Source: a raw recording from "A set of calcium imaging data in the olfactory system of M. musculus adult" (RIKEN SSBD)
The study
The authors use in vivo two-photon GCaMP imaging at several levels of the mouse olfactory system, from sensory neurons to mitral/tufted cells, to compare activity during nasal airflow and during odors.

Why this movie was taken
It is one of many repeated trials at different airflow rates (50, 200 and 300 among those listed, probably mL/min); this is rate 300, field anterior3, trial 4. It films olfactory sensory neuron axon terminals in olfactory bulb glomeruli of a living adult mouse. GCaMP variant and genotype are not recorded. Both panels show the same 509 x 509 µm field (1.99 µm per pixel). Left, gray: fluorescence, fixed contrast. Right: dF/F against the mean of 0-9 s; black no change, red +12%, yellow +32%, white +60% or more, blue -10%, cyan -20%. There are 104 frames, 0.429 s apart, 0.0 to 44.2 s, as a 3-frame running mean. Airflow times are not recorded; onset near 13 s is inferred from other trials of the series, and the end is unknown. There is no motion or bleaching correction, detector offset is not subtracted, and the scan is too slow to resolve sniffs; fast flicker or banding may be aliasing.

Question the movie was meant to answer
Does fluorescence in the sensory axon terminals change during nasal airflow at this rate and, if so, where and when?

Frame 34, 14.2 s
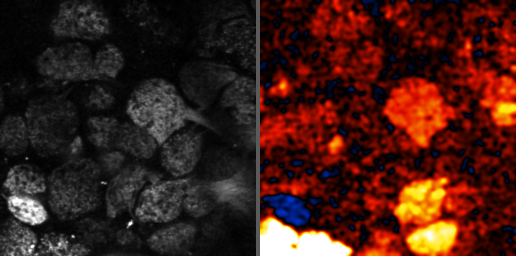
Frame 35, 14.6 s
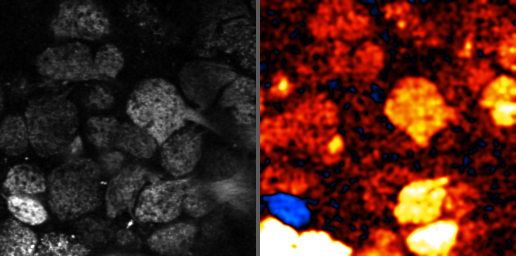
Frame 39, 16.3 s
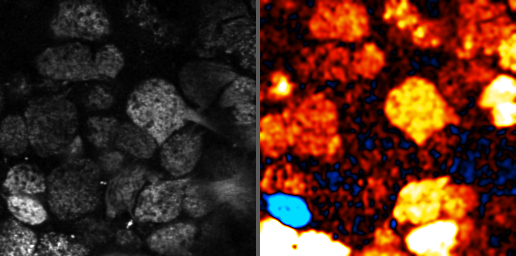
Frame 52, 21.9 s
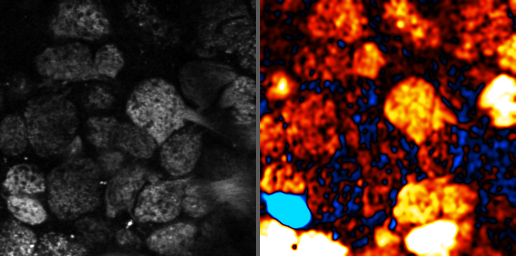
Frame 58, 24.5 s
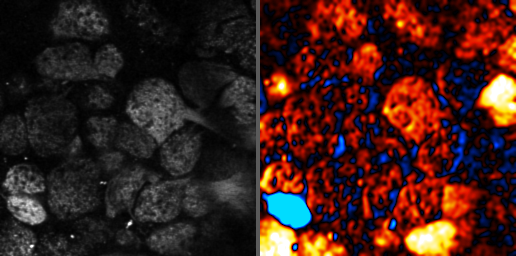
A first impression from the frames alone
One glomerulus loses sensory-terminal calcium signal, reversibly and by about 40%, while its neighbours are excited. Frames: the fall fills the outline, starts at about 13.7-14.2 s, bottoms near 42% below rest in raw fluorescence at about 22.7 s, begins to recover by 23.6 s and reaches about baseline by 33.5-34.8 s. Full reversal argues against bleaching, and an adjacent bright glomerulus that does not fall argues against a focus shift. Knowledge: airflow responses of sensory axons are usually reported as excitation, and presynaptic GABA-B inhibition is largely within a glomerulus. Inference: either these axons fire tonically at rest and flow silences them (loss of a resting odor, or inhibition at the cilia), or their terminals are inhibited presynaptically. The notes report the same fall in the other trials.

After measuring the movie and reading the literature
Airflow dims one resting-bright smell-input glomerulus
In one imaged field of a mouse's smell centre, the brightest resting cluster of smell-nerve endings dimmed reversibly when air flowed through the nose in all six recordings opened, by about 41% at two higher flow rates and 21% at the lowest; the cause was not tested.

What cannot be tested comes first. There is no recording of the matching cell bodies, no receptor blocker, no filtered air, no z-stack and no calcium-insensitive dye. The cause of what follows is therefore inferred.

What is seen is firm. In this field most responsive sensory-axon glomeruli brighten during rate-300 airflow, but the brightest resting one dims. In the main movie it starts at about 14 s, loses 42% by 22.7 s and is back by the mid-thirties. It did so in 6 of 6 trials opened: about 41-42% in four trials at 200-300 and 21-22% in two at 50. The largest sham drop before flow was 2.7%. All come from one field, presumably one animal.

Processing does not make it. It is in the gray panel, in pixels below the display ceiling, and lasts far longer than the 3-frame average. A small drift starts with flow and correlates with the dimming, but moving the baseline image by that much changes the region by 1%, and even a strong blur by 15%. The drift also outlasts the dimming. A small axial shift remains untested, though the touching glomerulus brightens at 300.

It is not a private property of one glomerulus. At 300 it stands nearly alone, with two weak dim tiles in one trial. At 200 and 50 other regions also fall, and in one rate-50 trial the lower central glomerulus falls as far.

Two explanations stay close. Sensory neurons of this type may be active at rest and lose drive in the nose, about 50%. For this, excitation of the large central and right-edge glomeruli rises two- to three-fold from 200 to 300 without a deeper dip. Inhibition at the terminal, about 40%, is supported by two measurements that count against my reading: the dip ranks with the late excitation of the intensely active corner below it, and begins 0.9-1.3 s after it. Indicator decay would explain some of that delay. Nor does resting brightness in general predict a fall at 200-300. Direct silencing by airflow is one untested nasal option.

The probable source paper (Iwata et al. 2017, inferred) could not be read, so its Fig. 1D may already show this. The nearest opened paper, PMC6768483, reports mild suppression of dorsal sensory input when nasal pressure changes. PMC13116878 describes tonic resting activity but found no significant group effect of clean air. What remains is a strong, repeatable single-glomerulus case of a known kind. Imaging the matching somata, and repeating with filtered air and with GABA-B/D2 blockers, would decide between nose and terminal.

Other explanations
1. Presynaptic inhibition at the terminal (GABA-B/D2 from bulb interneurons), about 40%. For: known mechanism; dip order follows the corner's late excitation and lags its onset. Against: at 300 the adjoining glomerulus rises 16-19% and at 50 the corner has decayed to 27-29% of its peak by 20 s while the dip persists.
2. Focus or motion, about 5%. For: a sideways drift begins with flow and correlates with the dip (r -0.37 to -0.69 in six trials); texture correlation base versus flow 0.86-0.93 is below the 0.99-1.00 of baseline halves, and at 50 below the adjoining glomerulus's 0.98. Against: shifting the baseline image by the maximum drift, 0.7 px, changes the ROI by 1%, by 2 px 4%, and a 4-px blur 15%; drift at 50 is only about 0.2 px with a 21% dip; drift persists at 32-39 s after recovery. Axial shift is not tested.
3. Blood absorption, pH or other non-calcium change, about 4%. Against: sharply confined to one outline. Not testable.
4. Bleaching or display clipping, under 1%: recovery in every trial; unclipped pixels fall too.
5. Among nasal causes, odor washout, an inhibitory contaminant in the air, mechanical or pressure effects, and changed temperature, CO2 or humidity cannot be separated.

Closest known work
Nearest opened: PMC6768483, calcium imaging of sensory input to the dorsal and lateral mouse bulb. Same: dorsal glomeruli show 'mild response suppression' to changed pressure at the nose, and most lateral glomeruli respond below breathing amplitude in clean air. Different: z-scores relative to room-air breathing, mild and pooled. Left as new: one resting-bright glomerulus repeatedly losing about 40% of its resting fluorescence.
PMC13116878 (opened): unequal resting glomerular activity partly driven by sensory neurons, reduced by nasal TTX and nostril plugging. Different: awake, mixed cell types, and clean air at 300 mL/min gave no significant group change, which goes against resting-odor washout as a general cause.
PMC7335155 (opened): mentions inhibitory responses in sensory glomeruli and names GABA-B/D2 suppression of terminals. Different: odors under constant flow.
PMC5676773 (not opened, abstract): odor inhibition of tonic sensory firing in Drosophila; analogy only.
Iwata 2017 and the mouse sensory-neuron inhibition study sought in a check were not readable.

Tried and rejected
Clipping (unclipped pixels fall too). In-plane drift and blur as sole cause (simulated changes 1-15%). Bleaching (recovery). General dimming at 300 (tile median +16 to +19%). Uniqueness at all flows: rejected. Resting brightness as general predictor of falling: no relation at 200-300. My earlier claim that the dip does not follow neighbour excitation: withdrawn for the corner, kept for the large central and right-edge glomeruli. Processing: the movie is a fixed-contrast, lightly smoothed 3-frame running mean of a single plane; averaging blurs onset by about one frame but cannot make a 20-s fall, and the fall is in the gray panel, so it is not made by the dF/F display. Without raw data the detector offset is unchecked. Movies 300_3 and 50_2 not opened (limit of five).

